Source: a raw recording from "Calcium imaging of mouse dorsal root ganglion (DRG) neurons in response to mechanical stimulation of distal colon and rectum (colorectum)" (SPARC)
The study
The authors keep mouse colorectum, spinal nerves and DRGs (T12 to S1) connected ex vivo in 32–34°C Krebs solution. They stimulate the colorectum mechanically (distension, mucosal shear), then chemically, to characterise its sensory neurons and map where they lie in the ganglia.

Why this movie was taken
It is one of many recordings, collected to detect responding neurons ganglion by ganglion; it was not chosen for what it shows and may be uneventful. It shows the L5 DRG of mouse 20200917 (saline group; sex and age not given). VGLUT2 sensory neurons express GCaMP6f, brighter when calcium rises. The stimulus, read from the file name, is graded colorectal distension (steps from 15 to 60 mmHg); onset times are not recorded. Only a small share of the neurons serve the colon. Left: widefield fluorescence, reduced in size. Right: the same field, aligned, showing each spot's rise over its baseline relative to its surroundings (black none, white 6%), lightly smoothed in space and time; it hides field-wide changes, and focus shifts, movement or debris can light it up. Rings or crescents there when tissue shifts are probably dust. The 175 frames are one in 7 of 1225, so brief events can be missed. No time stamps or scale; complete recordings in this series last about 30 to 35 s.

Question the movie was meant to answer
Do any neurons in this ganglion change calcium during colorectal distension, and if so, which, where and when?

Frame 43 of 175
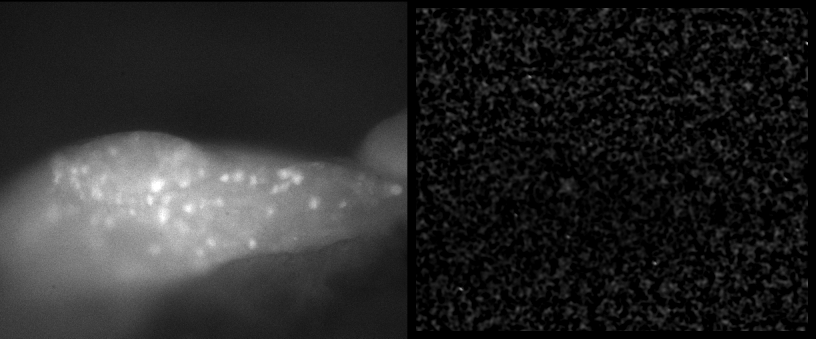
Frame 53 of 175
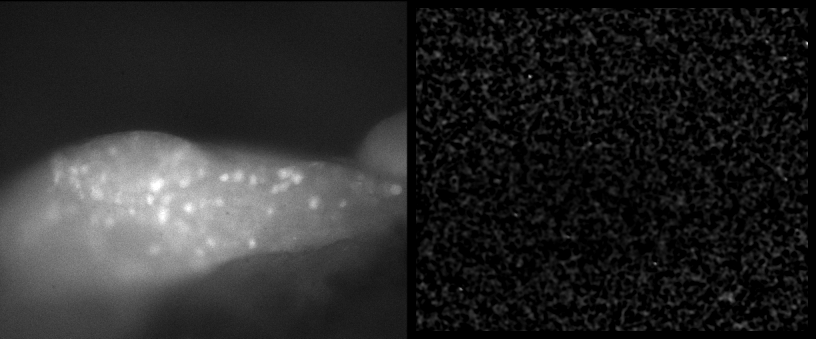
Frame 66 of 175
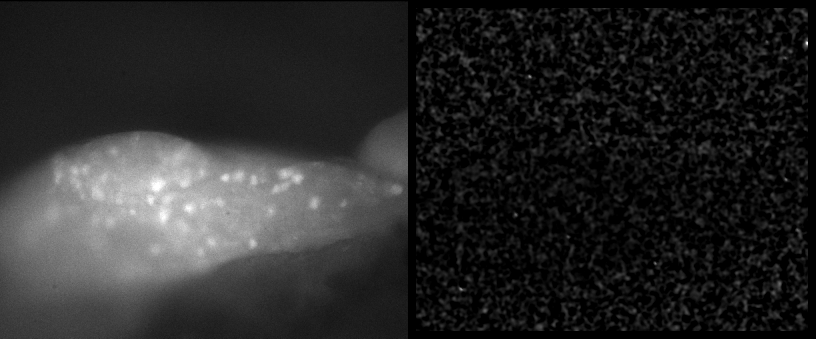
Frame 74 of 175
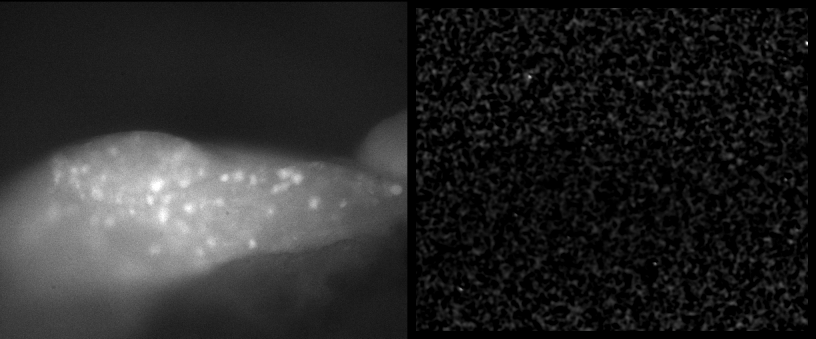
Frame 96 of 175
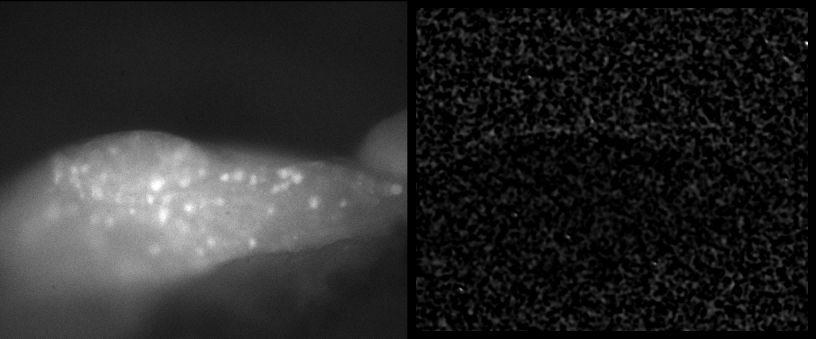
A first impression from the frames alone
The movement schedule may place the burst at a fourth step or just after release. Notes: small shifts occur near the start and at frames 36, 70 and 106, about 35 frames apart, at nearly the same frames in a second recording. Extending that interval predicts an event near frame 141. Seen: the dark zone under the upper margin, present from frame 108, is still traceable at 140 and largely gone at 145, and the domed-part neuron begins to glow by 150. Inference: if the shifts are pressure steps, the neuron fired either during the last, strongest step or just after release. The earlier view that it fired about 8 s after the last clear shift, tied to none, may have missed a weak event near 141.

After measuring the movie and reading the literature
Neuron fires seconds after the last pressure release
The ganglion's movement shows four inflation pulses ending at frame 130, with no further jolt near frame 141, and one nerve cell, which gave no clear response to any pulse, brightened weakly about 2 seconds and strongly about 4 seconds after the last one, once, for an unknown reason.

What is missing first: there is no pressure log, only one frame in seven is available, and no repeat trial resolves this cell. The cause of its burst is untested.

The question was when, relative to bowel inflation, the one bright neuron in the domed part of this ganglion fired. The first reader took shifts at frames 36, 70 and 106 as pressure steps and predicted another near 141.

The prediction fails. The left panel is already motion-corrected. Border plus residual shift, and tissue deformation, show four on/off pulses: 8-32, 40-65, 73-98 and 106-130. All 8 edges are detected in the main movie and in Lyr2, and in an L6 ganglion of another mouse, about 19 frames later; no such schedule shows in two other distension files. No edge appears at 138-144, or at its equivalent in L6: 0 of 3 movies. An injected edge half the smallest real one would have been seen; a quarter-size one might not. Frames 36 and 70 lie in off gaps, and the jump near 36 is an alignment flip.

The pulses fit the published 15, 30, 45 and 60 mmHg steps of 5 s, and this scaling gives a 35-s movie. The pressure labels are inferred.

The neuron gave no clear response to any pulse: on frames exceed off frames by 0.42%, but 6 of 78 other spots differ more, so a small response cannot be separated from movement. It rose weakly at 139-146 (1%, more than any of 78 spots), about 2 s after release, then burst at 150-166, about 4 s after, with peaks of 6.6 and 6.1%. The rise is confined to this cell; its ring stays flat. Alignment, smoothing and one-in-seven sampling made the false steps at 36 but could not make a local burst lasting about 16 frames, though they hide briefer events.

The fading dark zone accompanies slow recoil, taking 21 frames against 0-1 for pressure edges. In the main movie recoil centres on 149-150, near burst onset. Against a causal link: the weak rise comes before most of the recoil, recoil has one phase and the burst two peaks, Lyr2 recoils around 145, and the 2019 bath contains nifedipine. Gaps after the first three pulses are too short to test a late off-response. Spontaneous firing is the simplest account.

Lyr2 may be a simultaneous plane, so the schedule rests on two independent preparations. It is the source paper's protocol; what is left as new is one unexplained event in one cell. In the group's 2019 study 0.9% of colorectal afferents lay in L5, all high-threshold muscular, so this cell is not shown to serve the colon.

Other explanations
1. A step or release near 141 (first reader): 0.03. For: the neuron's weak rise begins near 139-141; a step below about a quarter of the smallest real edge would be missed. Against: pulse spacing is 33, a fourth pulse is already present, no edge in 3 of 3 movies. The reader's looser alternative, after release, is right for the burst, but the release is at 130.
2. Burst driven by late recoil of tissue or bowel: 0.15, untested. For: main-movie recoil midpoint 148.6-149.9, burst onset 150. Against: the weak rise at 139-146 comes before most of the recoil; recoil is monotonic, the burst has two peaks; larger and faster edges evoked nothing clear; Lyr2 recoil is centred at 145; the 2019 bath contains nifedipine. n = 1.
3. Off-response or afterdischarge to 60 mmHg: 0.15, untested. For: weak rise 2 s after the strongest pulse, then burst. Against: no clear response during the pulse; none after pulses 1-3, though their 1.6-s gaps are too short to show it.
4. Motion or focus artefact: 0.03. Against: 1 of 78 spots, flat ring, returns to baseline while tissue stays displaced.
5. Pulses are not the published protocol: 0.07. For: no log; absent in 2 of 5 distension files.

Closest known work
Nearest opened: PMC7991386 (opened in part): same group, preparation, stepped protocol and movement; differs in classing cells by responses during steps. What is left as new is only one cell's burst 2-4 s after the last step. PMC6513768 (opened in part): same preparation, 5-s steps, 27-s recordings, nifedipine; 7 of 791 colorectal afferents in L5, all high-threshold muscular, whereas this cell gave no clear response to any step. PMC3791392 (opened by keyword): stretch-activated calcium signals in mouse colonic endings under nifedipine; the passages returned show no post-release firing. PMC6288476 (review, opened by keyword): mesenteric afferents often adapt rapidly; no late post-release bursts in the passages returned. PMC5835233 and PMC5298880: seen in search only, not opened. Searches for off-response or afterdischarge gave no title or opening describing it; the search covers only open papers' titles and abstracts.

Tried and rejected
Raw frame differencing: contaminated by alignment flips. Residual shifts alone: hide the movement. Fast-fluctuation correlation to test whether Lyr1 and Lyr2 are one simultaneous two-plane recording: about 0; edge timing matches to about a frame, but fourth-step vertical shift (-2.6 v about -1 pixels) and recoil shape differ, so unresolved. Exponential recoil fit: worse than sigmoid in the main movie (rms 0.018 v 0.010), but in Lyr2 y-shear nearly equal (0.0155 v 0.0143), so delayed recoil is clear only in the main movie. Corrected in this version: 20200129_L6 does cover the equivalent of frame 141; the neuron is not called silent; the weak rise at 139-146 and the detector peak at 152 are reported. Two slowly rising spots (right, lower) drift through the movie, the lower with a step at pulse four; not pursued.

